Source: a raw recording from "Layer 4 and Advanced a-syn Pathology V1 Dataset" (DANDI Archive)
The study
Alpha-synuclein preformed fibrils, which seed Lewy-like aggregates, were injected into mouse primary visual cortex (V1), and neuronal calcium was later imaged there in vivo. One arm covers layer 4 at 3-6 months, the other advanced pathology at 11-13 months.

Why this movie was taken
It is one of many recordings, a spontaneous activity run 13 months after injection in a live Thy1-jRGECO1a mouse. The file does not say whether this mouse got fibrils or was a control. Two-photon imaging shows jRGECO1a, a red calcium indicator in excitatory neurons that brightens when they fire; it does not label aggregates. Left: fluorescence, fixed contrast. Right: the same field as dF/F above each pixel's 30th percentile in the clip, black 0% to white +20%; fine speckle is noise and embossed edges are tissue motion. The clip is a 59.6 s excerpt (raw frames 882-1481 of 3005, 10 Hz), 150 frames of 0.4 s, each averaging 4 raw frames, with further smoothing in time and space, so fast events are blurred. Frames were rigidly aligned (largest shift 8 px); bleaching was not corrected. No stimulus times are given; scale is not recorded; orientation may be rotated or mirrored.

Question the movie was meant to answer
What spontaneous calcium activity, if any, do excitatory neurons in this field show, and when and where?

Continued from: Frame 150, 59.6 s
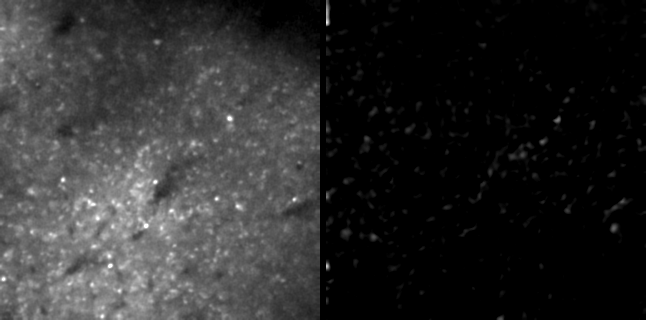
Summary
Excitatory neurons in visual cortex admit calcium when they spike, jRGECO1a brightens, and pumps and buffers then clear the calcium. Here a few compact structures did this briefly, at staggered times, and several did so repeatedly. One just left of the central vessel was active at 1.2-4.4, 12.4-13.6 and 15.2-16.4 s, then more weakly at 32.4 and 47.6-48.0 s, always on the same spot. One above the vessel fired at 12.8 and 17.2 s, and one in the lower right tissue at 26.4, 33.2-34.4, 38.8 and, rising, 59.2-59.6 s. Single firm bursts came above and left of the vessel at 9.2-9.6 s, below and left of it at 14.0-14.8 s, and in the upper left at 44.0-44.8 s. The strongest, at 30.4-32.8 s, filled a triangular core with thin extensions, probably a pyramidal cell body. Between these, the neuropil rose and fell by a few percent across the whole field, with crests typically 2-3 s apart. Puncta kept their brightness through most swings, so these were probably shared calcium changes in axons and dendrites. Real blurring movements occurred at about 11.6-13.6 and 34.0-36.4 s, when puncta lost 20-40% of their brightness.

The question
The movie answers this largely. Excitatory neurons show sparse, compact transients, roughly half a second to three seconds long, at separate sites and mostly different times. The clearest peak at 2.4 and 4.0, 9.6, 12.8-13.2 (two sites), 14.4, 15.6-16.0, 17.2, 31.6, 34.0 (34.0 s frame) and 44.4 s; weaker ones recur at known sites, and 18-26 s is quiet. Most are close in width to the core of the 31.6 s cell and about twice as wide as the puncta, so many are probably cell bodies, but scale is missing. Beneath them lies a field-wide neuropil fluctuation that a purely cellular account misses. Late activity is probably underestimated, because mean fluorescence fell about 7% over the clip. Treatment is unknown and aggregates are unlabelled, so the clip cannot test the reported rise in spontaneous activity and synchrony after fibril seeding in another cortical area (PMC8643497).

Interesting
1. A few cells carry much of the detected activity. The site left of the vessel fired in five episodes, the lower right site in four, and a far-left site probably in three or four. Recurrence on the same spot is highly likely to be real; dominance over the whole population is a guess from one minute. Extract motion-corrected traces over the whole recording and compare event rates across cells.

2. The neuropil swings look like shared network activity rather than movement. Regions across the field rise and fall together (median correlation about 0.75), while puncta neither dim with them nor lose their pattern. In other work, V1 neuropil is coherent over at least 200 µm (PMC5519560) and tracks the local field potential under anaesthesia (PMC9950142). Confidence is moderate, because slight motion remains and brain state is unknown. Record the local field potential and a calcium-insensitive reference fluorophore. Strong bursts outside the blurred periods showed no clear preference for the crests.

3. Many bright puncta persist without convincing transients. In other work, jRGECO1a accumulates in LAMP-1-positive lysosomes and responds poorly there (PMC4846379), also in Thy1-jRGECO1a lines (PMC6181368); lipofuscin builds up with age and could contribute. Confidence is moderate that they are not reporting firing, low on identity. Stain for LAMP1 and phosphorylated synuclein, and compare emission spectra and indicator-negative, age-matched mice with and without fibrils.

